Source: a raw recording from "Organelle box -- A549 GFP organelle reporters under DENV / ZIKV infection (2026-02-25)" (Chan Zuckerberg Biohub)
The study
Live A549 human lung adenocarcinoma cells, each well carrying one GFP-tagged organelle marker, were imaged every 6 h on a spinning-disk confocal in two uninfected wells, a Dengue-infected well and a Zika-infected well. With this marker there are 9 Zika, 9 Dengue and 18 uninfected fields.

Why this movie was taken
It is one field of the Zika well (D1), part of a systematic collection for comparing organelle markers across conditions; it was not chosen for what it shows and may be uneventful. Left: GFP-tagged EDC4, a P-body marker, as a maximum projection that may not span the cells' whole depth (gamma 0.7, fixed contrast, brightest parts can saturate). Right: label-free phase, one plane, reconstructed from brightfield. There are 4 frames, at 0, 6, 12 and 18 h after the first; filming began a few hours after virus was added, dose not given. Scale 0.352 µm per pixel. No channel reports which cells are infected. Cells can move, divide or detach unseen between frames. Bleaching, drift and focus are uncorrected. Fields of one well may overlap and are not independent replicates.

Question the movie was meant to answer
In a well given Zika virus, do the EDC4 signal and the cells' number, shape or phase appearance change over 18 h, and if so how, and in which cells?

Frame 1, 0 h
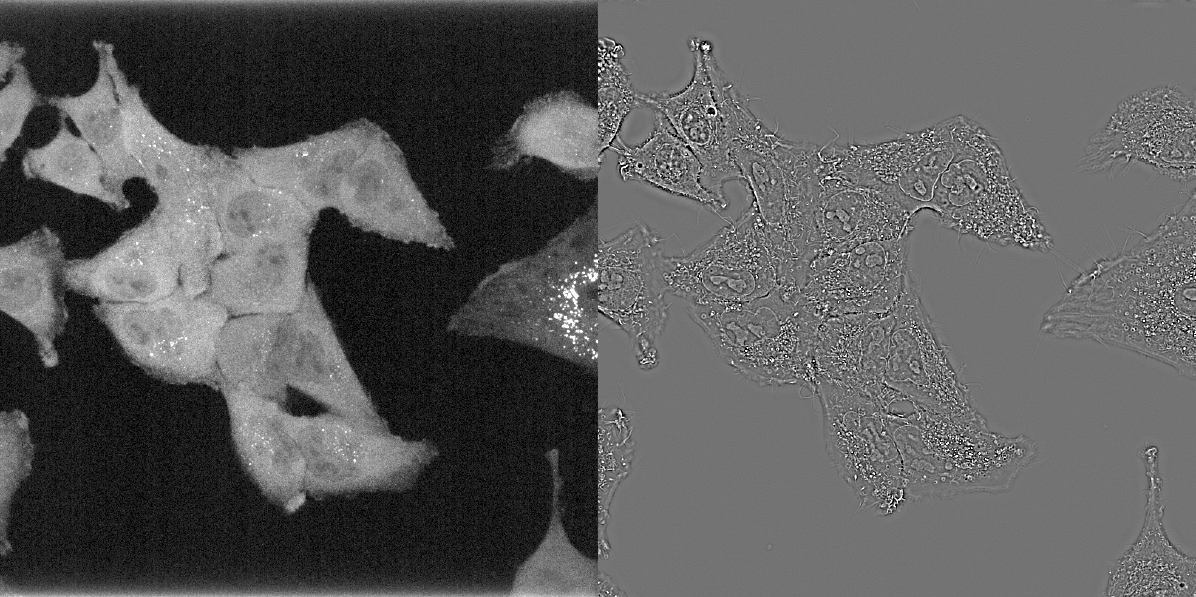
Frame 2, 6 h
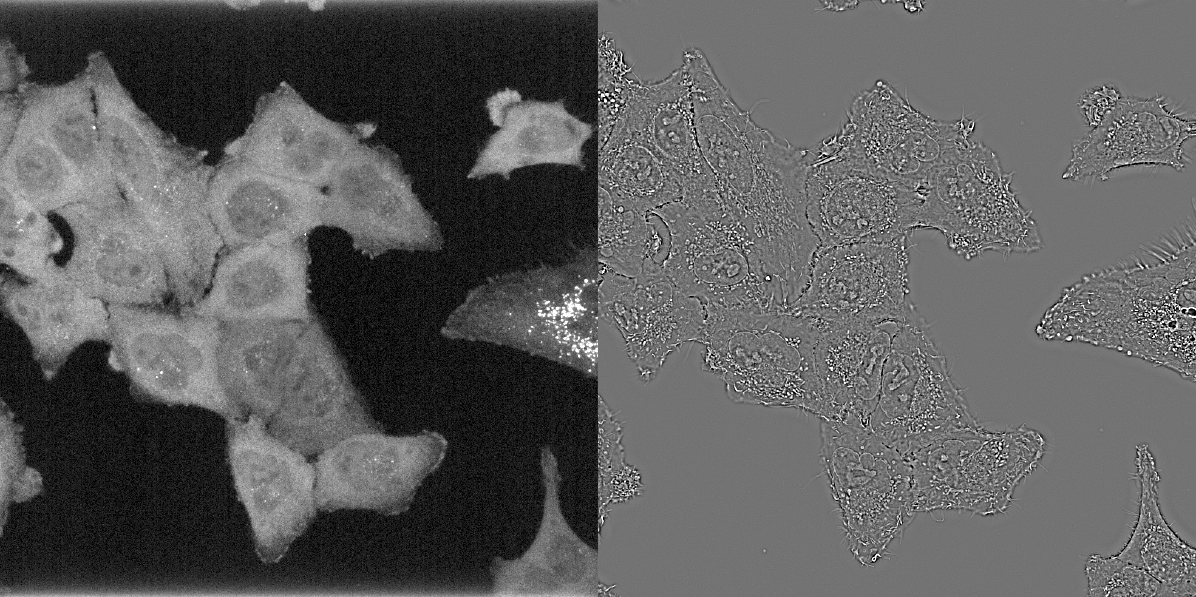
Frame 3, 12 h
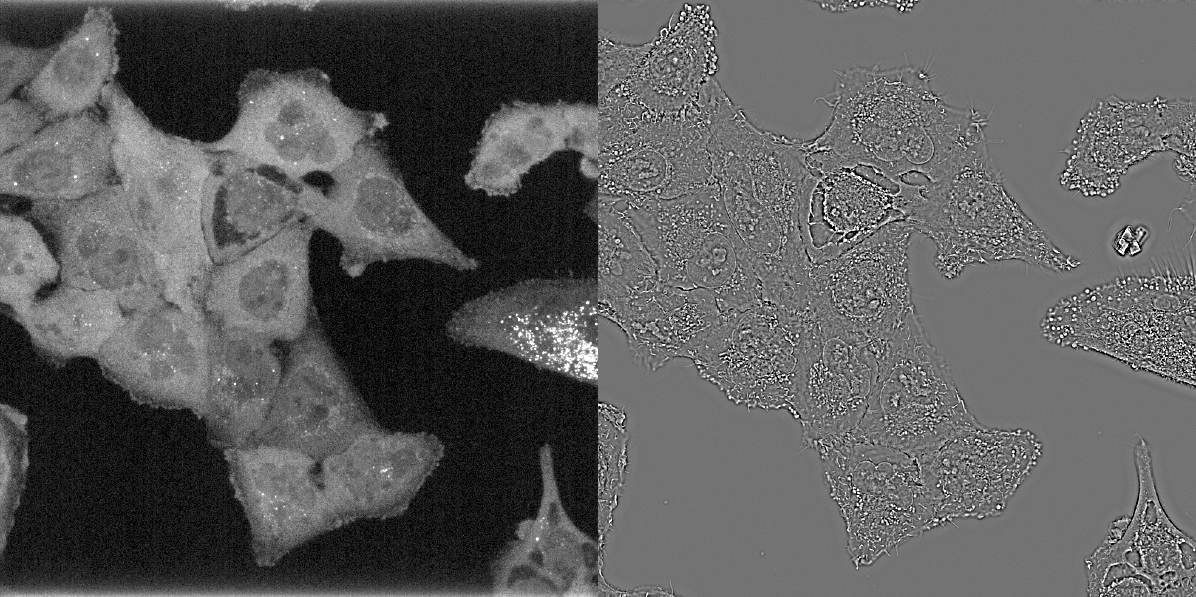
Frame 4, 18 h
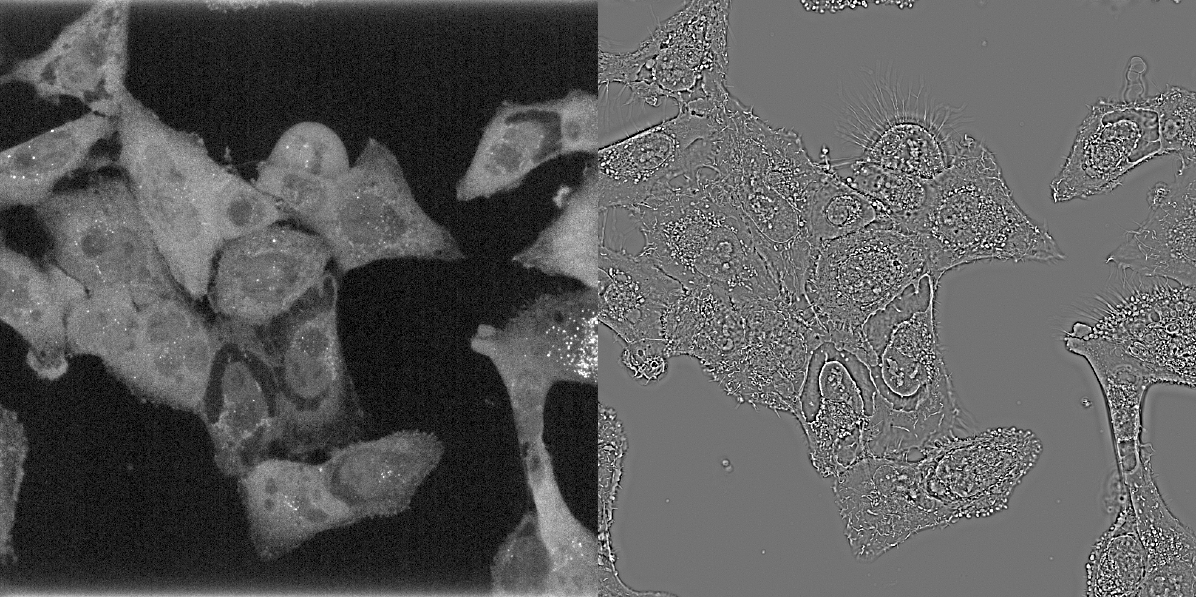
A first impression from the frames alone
A single wide EDC4-poor crescent separates the nucleus and its nearby cytoplasm from a thin peripheral sheet. Seen: at 12 and 18 h, broad, mostly continuous dark arcs partly surround a granular body that holds a nucleus and EDC4 puncta. The phase boundary is sharp, and a dim EDC4-containing rim or sheet lies outside it. The two lower-island cells had no such arc at 12 h, so the arcs formed within 6 h. No second, flattened nucleus is evident in their rims, which weakens a cell-in-cell reading without excluding it. Established: Zika causes ER-derived vacuolation in other human cells (PMC6971992). Inference: many vacuoles may have fused into one perinuclear cavity, or the cell body may have detached inward above an attached lamella. Either would be a distinct way of dividing the cytoplasm, with P-bodies kept on the nuclear side. Infection of these cells is unknown.

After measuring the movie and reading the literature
Zika-well cells show moat-like cavities around the nucleus
In one field of lung cells from a well given Zika virus, four cells show clear spaces wrapping part-way around the nucleus, at least three of them formed within six hours; they are most likely large vacuoles of a kind Zika is already known to cause, but neither infection nor cause was tested here.

What could not be tested comes first. There is no ER, membrane, nuclear or viral label and no 3D stack, so membrane origin, merging and viral cause stay open. The one group test I could run, automated counting, failed: two detectors also fired on ordinary gaps, and the second gave more hits in an uninfected field at 18 h (46) than in this one (26).

The crescents themselves are there in 4 of 4 named cells. GFP falls to 27-47% of the body's level, in arcs covering 145-285 degrees; 285 includes an adjoining gap. Three of four were absent one frame earlier (0, 20, 15 degrees); the fourth's onset could not be measured. Phase shows sharp walls. Maximum projection would tend to fill a cavity rather than create one, but it can make thin cytoplasm look dim, and it may miss depth. Single-plane phase agrees on the walls, yet its interior texture in cell A is no smoother than the rim, so projection of a thin sheet is not fully excluded. Gamma was undone and none of these levels saturate.

Two details change the first reading. Septa cross 2 of 4 arcs, so these are not single cavities. In B, C and ZIKV_0 cell E (3 of 5) the nucleus itself faces the cavity, with organelles and EDC4 signal gathered on the other side; in A and D (2 of 5) granular cytoplasm lies between.

Related large vacuoles occur in 2 of 2 other Zika movies, though crescents are clear in only one. By eye I saw none in 2 uninfected and 1 Dengue movies. That reading was not blind, covered only late frames in the uninfected movies, and rests on one well per virus, so I claim no Zika effect.

Intracellular vacuoles packed around the nucleus are the best explanation (about 75%): septa and separate vacuoles next to a crescent favour it over a retracted cell body, and no second nucleus is seen in 4 of 4 rims, which weakens cell-in-cell. A Dengue cell with a granular body in a dim lamella shows that retraction can mimic part of this. A ballooned nuclear envelope remains possible but unproven.

The record reports none of it. The nearest paper opened, review PMC6971992, describes ER-derived vacuoles and paraptosis-like death in Zika-infected cells; PMC7697661, PMC9555206 and PMC7508361 add other human cells. An A549 Zika study mentions rounding, not vacuoles, in the passages read. Monel et al. could not be opened and may already show this. What is left as new is the shape and layout in a handful of live A549 cells.

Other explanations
1) Cell body drawn inward above a thin attached lamella (about 10-12%). For: rounded granular body in A, residual GFP, phase texture like the rim in A; a Dengue cell at 12 h shows a granular body with a sharp edge inside a dim broad lamella, so the look can partly arise that way. Against: septa in A and D, bare nuclear edge in B and C, closed outer walls. Not excluded per cell.
2) Cell-in-cell (about 5%). Against: no second nucleus in 4 of 4 and a single-nucleus cell at the place one frame earlier in A-C; no membrane test.
3) Dilated nuclear-envelope lumen (10-12%, overlapping with ER origin). For: nucleus faces the cavity in B, C, E (3 of 5). Against: organelles between in A and D (2 of 5); a vacuole pressed on the nucleus would look the same.
4) Gaps between neighbouring cells: explain the 21 inspected detector hits in uninfected and Dengue fields (gaps, thin lamellae or edges) and part of the dark area at B and C; not the walled arcs.
5) Macropinosomes or swollen endolysosomes: cannot be told from ER by EDC4.
6) Focus, saturation, gamma: unlikely, since phase agrees.
7) A well-specific stress unrelated to virus: untested, because there is a single Zika well.

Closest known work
Nearest opened: PMC6971992 (passages), a review stating that time-lapse and electron microscopy revealed extensive ER-derived vacuoles in Zika-infected cells, ending in paraptosis-like death (citing Monel et al. 2017). Same: vacuolation over time. Left as new: only the perinuclear crescent shape, septa and polar organelle patch in live A549, with infection unknown.
PMC5470047 (Monel et al., the primary paper): attempted, not available; it may already picture this.
PMC7697661 (passages): numerous vacuoles by EM in Zika-infected neural progenitors.
PMC9555206 (passages): 217/247 (88%) infected neural progenitors vacuole-positive.
PMC7508361 (passages): strong vacuolation in infected human myoblasts.
PMC9431523 (passages): Zika in A549; rounding from about 24 h, no vacuoles mentioned in the passages found, which counts mildly against routine A549 vacuolation.
PMC10264389 (not opened; abstract opening only): outer nuclear membrane swelling on ER perturbation, without virus.

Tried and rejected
(a) GFP void detector, 6 movies x 4 frames. Dark fraction at 18 h: Zika 5.2, 4.3, 4.0%; uninfected 2.4, 3.4%; Dengue 3.1%. Against: uninfected1_5 gave 4.4% at 6 h, uninfected2_1 3.7% at 12 h, Dengue 3.9% and ZIKV_0 4.2% at 0 h. Overlays show mostly gaps between cells. Not evidence either way.
(b) Grid search for arcs: recovers B (232 deg) and D (217), but gives up to 180-187 deg in uninfected and 210 in Dengue, and 46 hits in uninfected2_1 at 18 h against 26 in the main movie. All 21 control and Dengue hits inspected were gaps, thin lamellae or edges; some Zika hits were too, e.g. thin sheet at ZIKV_0 px 554,365. So it fails as a group test.
(c) Fate of A after 12 h: identity uncertain, not claimed.
(d) Blind scoring: not possible after labels were seen.
(e) Dark oval in a Dengue cell at 6 h and small clear spaces between cells in uninfected2_1 at 18 h: seen, not crescents, not followed up.

